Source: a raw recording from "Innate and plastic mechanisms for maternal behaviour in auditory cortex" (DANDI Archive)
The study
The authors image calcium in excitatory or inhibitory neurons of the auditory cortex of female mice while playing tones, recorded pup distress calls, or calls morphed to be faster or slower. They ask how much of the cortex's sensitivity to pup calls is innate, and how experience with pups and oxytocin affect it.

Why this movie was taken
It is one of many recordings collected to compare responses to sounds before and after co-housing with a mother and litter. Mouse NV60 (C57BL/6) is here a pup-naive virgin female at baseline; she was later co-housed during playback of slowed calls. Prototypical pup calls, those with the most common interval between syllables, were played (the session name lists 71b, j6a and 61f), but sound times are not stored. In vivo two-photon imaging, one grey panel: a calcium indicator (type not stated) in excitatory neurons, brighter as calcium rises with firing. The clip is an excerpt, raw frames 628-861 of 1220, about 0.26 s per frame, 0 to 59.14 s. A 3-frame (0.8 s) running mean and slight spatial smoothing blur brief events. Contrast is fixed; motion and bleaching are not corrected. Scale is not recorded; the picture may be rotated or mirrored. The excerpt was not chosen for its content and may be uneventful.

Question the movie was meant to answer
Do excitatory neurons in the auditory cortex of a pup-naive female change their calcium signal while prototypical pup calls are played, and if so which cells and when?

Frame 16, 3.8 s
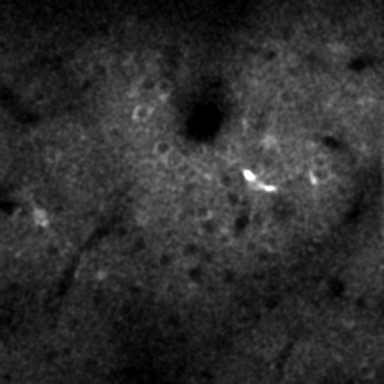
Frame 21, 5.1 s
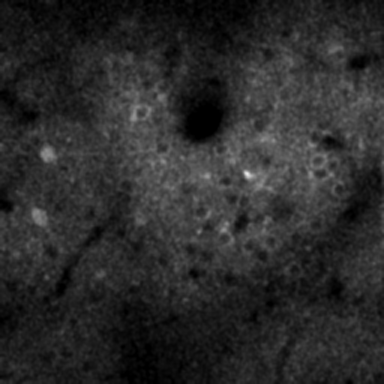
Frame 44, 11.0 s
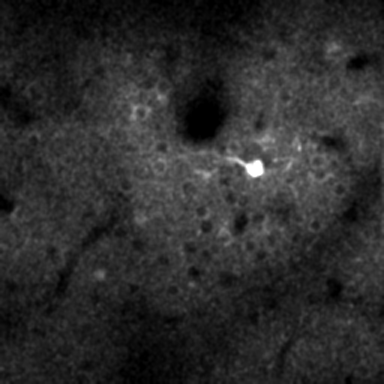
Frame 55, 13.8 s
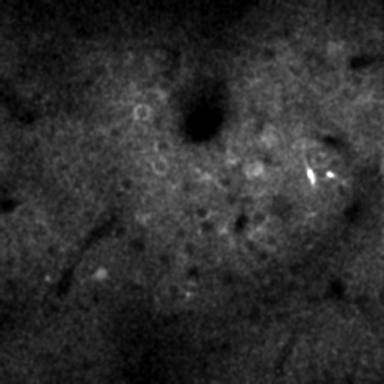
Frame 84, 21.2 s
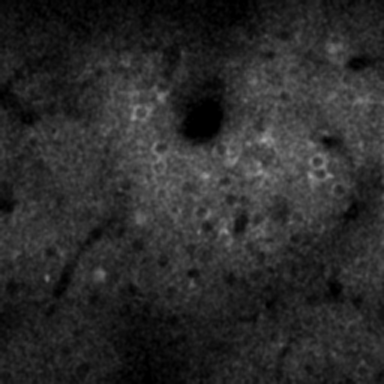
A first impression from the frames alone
Neuropil rises by a few percent every 10.2 s, with a small recurring set of partner cells. Seen: six small rises near 4.1, 14.3, 24.4, 34.7, 44.8 and 55.2 s. The kinked dendrite joins most of them and the field-edge soma joins four. The notes found that image sharpness and sideways motion do not share this period. Inference: such even spacing favours an external clock, probably playback, and would mean that a pup-naive female's excitatory network receives call-locked input while most somata stay near rest. Sound-evoked twitch or arousal, a light or electrical artefact of the playback device, or a slow vascular rhythm could also produce it. Four other recordings in the dataset showed no clear ten-second rhythm, which weakens a simple playback account unless their timing differed.

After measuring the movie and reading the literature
A pup-call clock drives few cortical processes
In the hearing cortex of a mouse that had never met pups, the background calcium glow rose on 6 of 6 beats spaced 40 camera frames (10.2 s) apart and three cells or branches joined some of them, most likely because sounds were being played on that clock, although the sound times were not stored.

Sound can reach auditory cortex as input spread through a mesh of fine processes and as firing in a few cells. First, what could not be tested: the sound times are not stored, so neither playback nor hearing is proved as the cause.

What is seen is solid. Six of six neuropil rises peak at phase 4-5 of a 40-frame cycle, period 39.99 +- 0.03 frames or 10.24 s. In pixels well away from every active structure they measure 3.6-5.8%, and each exceeds every off-phase moment. In a looser mask spontaneous rises are as large, one of them 8.4%. 

Three structures named by the first reader recur: the kinked dendrite and edge soma on 4 of 6 trials, the elongated process on 3 of 6. A map made from five trials recognises the sixth in 6 of 6. Large bursts in three other bright structures fall off the clock, and the dendrite sometimes fires off it too.

The first reader thought other recordings lacked the rhythm. For neuropil alone that holds, 0 of 5. For structures, 2 of 5 movies share the phase. In a second recording of this field, the main movie's map peaks three times, always at phase 5, but three of six trials are silent, its own leave-one-out test fails and its neuropil falls on two trials. In a different mouse, two spots peak at phase 3-5 and 4 of 5 trials pass. The other three movies show no clear locking.

I infer that trials were timed with the microscope and that a sound was the event. Three of the four recording lengths fit 40-frame trials plus 20 frames; that match is post hoc. One sister response begins slightly early. Device light is unlikely: the rise is several times larger at upper right than along the bottom at similar brightness, but the lumen is clipped and cannot decide. Motion is raised mainly in one of six trials, so sound-evoked arousal remains the chief rival. The three-frame averaging cannot create a 40-frame cycle; the excerpt covers six trials only.

Responses of naive females to prototypical calls are the source study's own subject, though its text could not be opened. The nearest paper I opened, PMC5830453, studies sparse pup-call responses in naive mice. What is left is modest: in one field, neuropil rises on every trial while visible structures join some. A dendrite whose strength repeats every third trial hints at call identity, but whole maps do not support it. The stimulus log would settle it.

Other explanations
1) Sound-evoked arousal or twitch. For: phase-0 motion ranks 4 of 40 and event 5 moves 0.76 px. Against: five of six events have ordinary motion and different structures respond on different trials. No face video. 10% as main cause.
2) Light or electrical artefact of the playback device. Against: graded at matched brightness, structure-specific, about 2 s time course; lumen flat but clipped, so not decisive. 3%.
3) Slow vascular rhythm. Against: 40-frame period and shared phase across recordings; vessel area unrelated. 2%.
4) Coincidence of spontaneous events. Against: leave-one-out 6 of 6, surrogates, two other movies. 2%.
5) Focus shift. Against: image match does not track neuropil. May contribute to the dips after the rises. 1%.
6) Spill from bright structures. Against: the rise persists in pixels well away from them, 6 of 6. Out-of-focus cells and dendrites cannot be separated from neuropil.
7) Processing. A 3-frame running mean and slight blur cannot make a 40-frame period; they widen and advance onsets by about one frame. The excerpt holds only six cycles of 30, so persistence through the recording is unknown.

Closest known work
Nearest opened: PMC5830453 (passages). Same: sparse auditory cortex responses to pup calls studied in naive females and mothers. Differs: electrophysiology of tagged neurons; no neuropil in the passages read.
PMC7459331 (passages): two-photon, a few layer 2/3 cells respond very strongly amid weak neighbours; trained artificial sounds.
PMC7331716 (passages): subtracts neuropil (factor 0.9) as contamination in A1 imaging.
PMC8387235 (passages): virgin cortical responses to pup-call playback rise with co-housing; single units and photometry.
PMC13321355 (passages): experience and pup-call responses brain-wide, citing the source.
PMC7677212 (source; could not be opened, abstract only).
Left as new: only the description that clean neuropil rises on 6 of 6 trials while the named structures join 3-4 of 6, in one field of one mouse.

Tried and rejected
First vessel mask missed the lumen by 26 px (montage label strip); replaced in a check. Field-mean neuropil was too weak across movies; structure maps used instead. Raw sharpness scales with brightness; image correlation used instead. Three-call rotation on whole maps: not supported. Maps built at other phases sometimes scored positive in the sister movie too (0.73 with 31 pixels, 1.34 with 3) against 1.27 with 207 for phase 0, so the peak times carry that replication. At lower prominence cuts (0.6, 0.4) the sister trace has further small peaks off phase. In the main movie phase 1 scores as well as phase 0, so onset is known only to about a frame.

